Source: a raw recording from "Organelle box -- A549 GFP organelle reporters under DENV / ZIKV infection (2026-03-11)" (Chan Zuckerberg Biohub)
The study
Live A549 human lung adenocarcinoma cells, each well carrying one GFP-tagged organelle marker, were imaged in 3D every 6 hours on a spinning-disk confocal. Conditions were two uninfected wells, one with dengue virus and one with Zika virus; no dose is given.

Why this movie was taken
It is one of 17 uninfected control fields with this marker (wells A4 and B4; this one is A4), for comparison with nine dengue and nine Zika fields. It was not chosen for what it shows and may be uneventful. Two grey panels show the same field. Left: GFP-tagged RPL36, a marker for ribosomes, as a maximum projection that may not span the cells' whole depth, with gamma 0.7 and fixed contrast; the brightest parts can saturate. Right: label-free phase, one plane, reconstructed from brightfield. Scale 0.353 µm per pixel. Only four frames, at 0, 6, 12 and 18 h after the first, so cells can move, divide or detach unseen between frames. Bleaching, drift and focus are uncorrected. Fields of one well may overlap and are not independent replicates.

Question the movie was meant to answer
In uninfected cells, how are the RPL36 signal and the cells' number, shape and position arranged, and do they change over 18 h?

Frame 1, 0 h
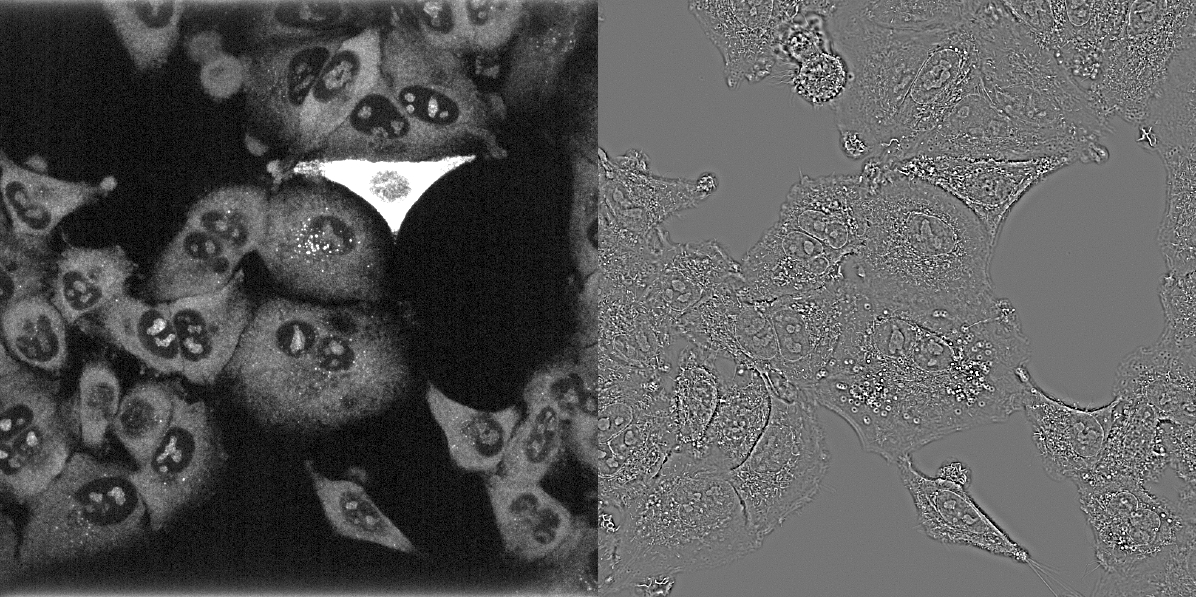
These A549 cells are making and using ribosomes, and tagged RPL36 shows both ends of that route. RPL36 is a large-subunit protein: it is translated in the cytoplasm, imported into the nucleus, assembled with rRNA in nucleoli, then exported in pre-60S particles. Most cells match this, with signal throughout the cytoplasm, dark nucleoplasm and one to several irregular nucleoli. Signal alone cannot separate assembled ribosomes from free tagged protein or measure translation.

The cells form spread, adherent islands, leaving nearly a third of the field empty, so there is room to migrate and divide. The large central cell appears binucleate, and phase shows many refractile vesicles or droplets clumped around its nuclei. Its upper neighbour carries bright puncta beside the nucleus, possibly lysosomes receiving ribosomal protein, or autofluorescent granules. One concave, triangular cell stretched between neighbours saturates the display, so it probably overexpresses the tag. Its nucleus is still dimmer than its cytoplasm, but clipping hides by how much.

Some cells may be in or near mitosis. In a rounded, granular pair near the upper island, one cell has a short zone with less RPL36, as a chromosome plate would leave; its dimmer, blebbed partner may be dying. Two compact, touching cells in the left island lack sharp nucleoli, as early G1 daughters would.

With no virus added, the series tests how much ribosome distribution, cell number and shape drift over 18 h, the baseline for judging dengue and Zika effects.

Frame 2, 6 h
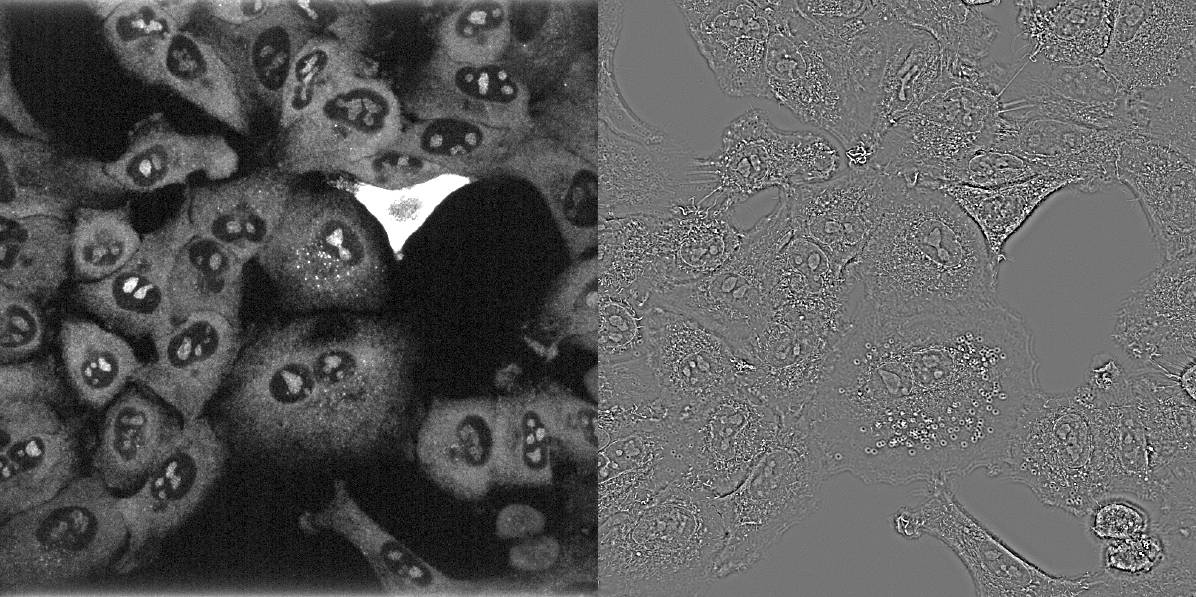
The islands are rearranging and probably proliferating while ribosome production continues. Cells have moved into the open space at upper left, one with a broad leading lobe and trailing retraction fibres, and the empty area has fallen from about 29% to 17% of the field. Two cells whose nuclei lay side by side left of the binucleate cell now appear to have separated.

At lower right, a touching rounded pair sits about where a spread cell with a strongly lobed nucleus, or more than one nucleus, and faint nucleoli lay before. The pair's RPL36 signal is diffuse, without obvious nucleoli, as expected when nucleoli disassemble in mitosis, so this is probably a recent division. The earlier rounded pair is gone and spread cells lie nearby; re-spread daughters are plausible, but detachment remains possible.

Most nuclei keep bright nucleoli, and cells with distinct nucleoli now occupy the place of the two compact left-island cells, as expected if those were leaving mitosis. The punctate cell's nucleolus looks brighter and more compact, which could reflect focus, while its puncta persist but are more scattered, fitting long-lived vesicles. The central cell remains binucleate; its droplets have spread from tight clumps into a looser arc of separate bodies, suggesting that it is moving them about its cytoplasm. The saturated cell has survived but drawn in its span, so its bright signal does not mark imminent death.

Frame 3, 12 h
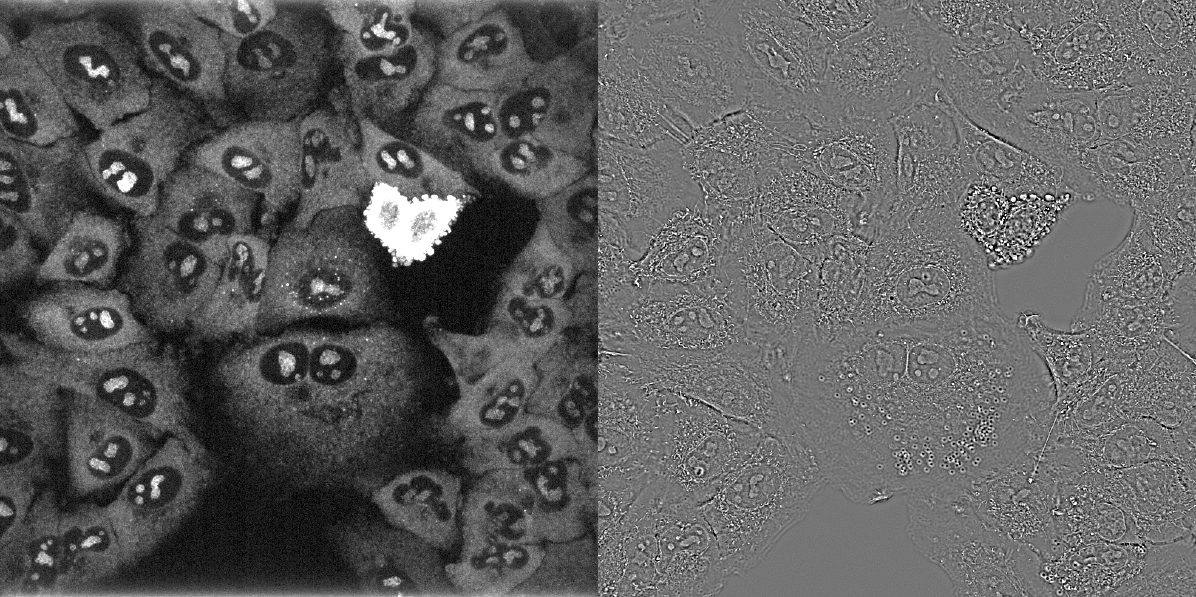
The monolayer is closing as cells spread, migrate and probably divide. Cells with bright nucleoli now fill the upper-left space, the gap beside the punctate cell has shrunk by more than half, and only about 8% of the field is empty; a wide gap below the binucleate cell stays open. Nucleoli also stand out more: their signal is typically about 2.5 times that of the surrounding cytoplasm, against about 1.5 at the start. This may mean more ribosomal protein entering assembly, but cell shape and focus could contribute.

The saturated cell has become a compact, heavily blebbed mass with two dimmer nuclear areas, and phase shows a seam between them. It most likely divided unseen: two daughters inheriting its high RPL36 load would look like this, and blebbing is common as cells exit mitosis. The seam makes failed cytokinesis less likely, though early apoptosis remains possible.

The rounded pair at lower right is gone, and several spread cells with lobed nuclei and re-formed nucleoli crowd that region. The cell that preceded the pair also had a lobed nuclear outline, so its daughters may be among them, though immigration could also explain the crowd.

The binucleate cell's nuclei now press together, each with distinct nucleoli, while its droplets have shifted toward the cell's lower side and fewer are sharp in this plane. The punctate cell keeps a similar number of puncta, many now around its nucleus, which fits redistribution rather than turnover.

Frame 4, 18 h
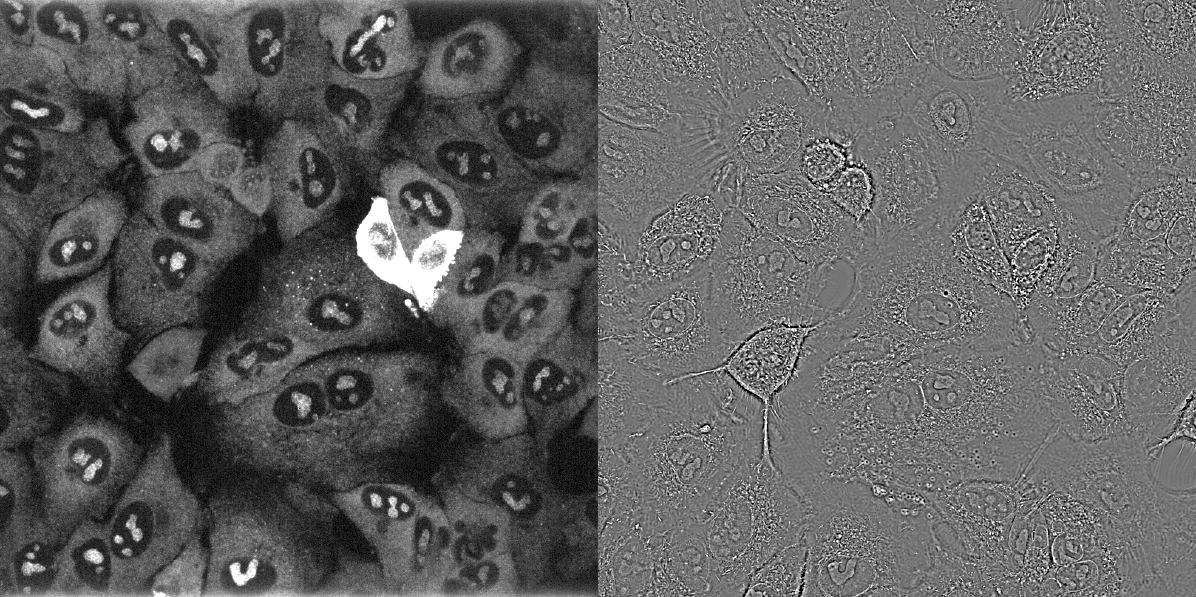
The overexpressing cell most likely did divide: its blebbed mass has resolved into two tapered cells with a visible boundary and one nucleus each. Their blebbing has mostly subsided, persisting along one daughter's edge, so early apoptosis and failed cytokinesis are now less likely. Both keep the high RPL36 load, probably inherited, and one nucleus shows a brighter, nucleolus-like body against dimmer nucleoplasm. The small bright fragments at one tip may be shed cytoplasm.

Proliferation probably continues elsewhere. A new touching, rounded pair at upper left has diffuse RPL36 without clear nucleoli, matching a recent division. Left of the binucleate cell, another cell has drawn in, leaving long retraction fibres, and its nucleoli are indistinct, so it may be entering mitosis or retracting under stress.

The layer is now almost continuous: cells have closed the central gap and the wide gap below, leaving about 1% of the field empty, and a neighbour has wedged itself between the punctate and binucleate cells. The punctate cell has spread, and its puncta are at least as numerous as before and more scattered, as long-lived vesicles carried out with the cytoplasm would be. The binucleate cell has not divided, and few of its droplets remain sharp, through loss, dispersal or a change of focus. Most interphase cells keep the same nucleolar-cytoplasmic pattern, with nucleoli still more prominent than at the start (about 2.3 times cytoplasm). The infection comparison must allow for this drift, crowding and mitosis.

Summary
These A549 cells continue to make ribosomes while they migrate, spread and proliferate. RPL36 is translated in the cytoplasm, joins rRNA in nucleoli and leaves the nucleus in pre-60S particles. Most interphase cells match this route at every time, with signal in the cytoplasm, dark nucleoplasm and brighter nucleoli.

At 0 h the cells form islands with wide gaps. By 6 h they have moved into some of that space, and a rounded pair with diffuse RPL36 has replaced a spread cell with a lobed nucleus at lower right, probably by division. By 12 h spread cells with lobed nuclei crowd that region. At 18 h the gaps are nearly closed and another rounded pair has appeared.

The saturated cell draws in its span by 6 h, is a blebbed mass with two nuclear areas at 12 h, and is two bounded, very bright cells at 18 h, most likely daughters. The central cell stays binucleate throughout.

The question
The movie answers this partly. All four frames show RPL36 in nucleoli and cytoplasm with dark nucleoplasm in most interphase cells. The exceptions are rounded, compact or retracted cells; in the saturated lineage clipping hides the true ratio. The pattern is stable but its balance shifts: nucleolar signal rises from about 1.5 times cytoplasm at 0 h to 1.8, 2.5 and 2.3 at later times, while the nucleoplasm stays near 0.3. Three other uninfected fields also end higher than they start, less steadily. The cause is open: recovery from plating, crowding, cell shape, focus or bleaching.

Cell arrangement clearly changes: empty area falls from about 29% of the field to 17%, 8% and 1%. Nuclei counted by eye rise from roughly 34 to 38, 45 and 50, but division and immigration cannot be fully separated at 6 h intervals. Most cells stay spread; a few round or retract. Saturation hides changes in the brightest lineage.

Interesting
1. The saturated cell and its probable daughters carry far more tagged RPL36 than their neighbours, including in the nucleus. Excess tagged protein may outrun assembly with rRNA; in HeLa cells ribosomal proteins are made in excess and the unassembled part is degraded in the nucleoplasm (PMC1885954). The high load is clear, but a disturbed distribution is not: the usual nuclear-to-cytoplasmic ratio would need cytoplasm only about 1.2 to 1.8 times above the display ceiling. Unsaturated imaging, sucrose-gradient fractionation of sorted bright cells and p53 staining would test it.

2. The central cell remains binucleate for 18 h, with distinct nucleoli, while its droplets go from tight clumps at 0 h to a loose arc at 6 h, gather on one side at 12 h and are few at 18 h. It may be arrested after failed cytokinesis, but fusion is possible and 18 h is too short to prove arrest; focus may explain some droplet loss. Longer tracking, EdU, p21 and a lipid dye would help.

3. One cell's cytoplasmic puncta persist for 18 h and spread outward from beside the nucleus. Lysosomes holding ribosomal protein, tag aggregates or autofluorescence could explain them; confidence is low. LysoTracker, an autophagy inhibitor and untagged controls would distinguish these.

